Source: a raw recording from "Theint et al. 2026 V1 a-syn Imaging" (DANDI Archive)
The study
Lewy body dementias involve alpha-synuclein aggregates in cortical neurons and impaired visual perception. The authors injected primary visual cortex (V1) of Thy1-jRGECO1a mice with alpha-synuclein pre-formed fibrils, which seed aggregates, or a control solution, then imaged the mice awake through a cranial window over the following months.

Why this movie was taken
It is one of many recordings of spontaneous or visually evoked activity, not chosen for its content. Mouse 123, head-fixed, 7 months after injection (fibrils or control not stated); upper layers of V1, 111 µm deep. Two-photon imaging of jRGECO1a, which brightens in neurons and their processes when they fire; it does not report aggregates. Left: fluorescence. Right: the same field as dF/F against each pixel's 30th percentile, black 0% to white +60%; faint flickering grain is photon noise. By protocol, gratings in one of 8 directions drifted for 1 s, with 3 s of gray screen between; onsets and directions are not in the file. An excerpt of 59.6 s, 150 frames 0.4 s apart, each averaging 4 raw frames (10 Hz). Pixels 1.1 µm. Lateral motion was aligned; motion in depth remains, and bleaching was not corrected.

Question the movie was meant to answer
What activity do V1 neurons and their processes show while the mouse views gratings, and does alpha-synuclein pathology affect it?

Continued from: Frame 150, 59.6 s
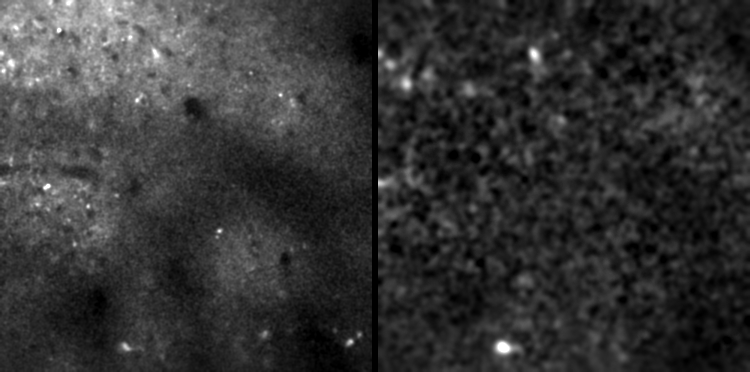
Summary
Pyramidal cells in upper V1 combine visual, local and state-dependent input. When they spike, calcium entry brightens jRGECO1a in somata and processes. Here sparse, staggered firing of single cells ran alongside diffuse neuropil rises, usually lasting about a second. Most rises recur about every 4 s, the length of the stimulus cycle: strong at 8.0, 11.6, 27.6, 31.6, 39.6 and 59.6 s (8-14% above rest), weaker near 4, 15.6, 19.6, 23.6, 35.6, 44, 47.6, 52 and 55.6 s. Others, at 16.8, 26.0 and 41.2 s, fall off that rhythm, as does a local patch below the curved vessel at 5.2-6.0 s. Several favoured the upper-right tissue. Some cells fired while neuropil was quiet, such as an upper-left cell (24.4-25.6 s), the cell above the curved vessel (38.0-38.8 s) and a ring-shaped soma (49.2 s). A structure just above that vessel lit up with a thin process at 2.4, 27.2, 40.8 and 46.0 s, probably a soma and its dendrite.

The lower-edge structure, probably a small soma, recurred on all 16 cycles, peaking about one frame after the neuropil. Small static puncta showed a slow settling of depth from about 12 to 18 s, but no focal jump accompanied the waves or dips.

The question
The movie answers the first half fairly well and the second not at all. Field-wide neuropil and the lower-edge cell both follow a 4.0 s period, carrying about a quarter and half of their variance, well above chance. The brightest puncta do not share it, so it is not a change of illumination. A similar field-wide period of about 4 s appears in grating recordings from this mouse at 58 µm and from mouse 122, but not in this mouse's recording in front of a black screen. Visual drive is therefore very likely, although a small leak of screen light cannot be excluded. In other mice, V1 neuropil responds to gratings more reliably than nearby cells [PMC5519560], as here, where most cells fired on few cycles. Without grating onsets or directions, neither latency nor tuning can be shown. One mouse of unstated treatment, without an aggregate marker, cannot reveal an alpha-synuclein effect.

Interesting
1. The lower-edge cell responds on every cycle, although direction varies by protocol. It could be broadly tuned or respond to grating onset or offset; its strength varies from cycle to cycle (weak at 24.4 s, strong at 28.0 s). I am fairly confident that it is visually driven, and unsure about tuning. Aligning it to stimulus timestamps and directions would test this.

2. The upper-right neuropil exceeds the rest of the field most clearly in the off-rhythm waves (16.8, 26.0, 41.2 s), and also in some on-rhythm ones (11.6, 31.6 s). It may receive an arousal-related or local input on top of the visual one. Confidence is low to moderate, since only three clear off-rhythm waves occur and labelling density varies. Retinotopic mapping, pupil and running records, and axon-targeted sensors could separate these.

3. Field-wide dips (12.8, 30.4, 33.2, 45.6 s) follow shared rises, while bright puncta mostly hold steady. They could be lulls in synaptic input after a wave; slight movement may contribute at 12.4-12.8 s, and haemodynamic absorption cannot be fully excluded. Confidence is moderate. Vessel-diameter measurement, behavioural video and a calcium-insensitive fluorophore would test it.

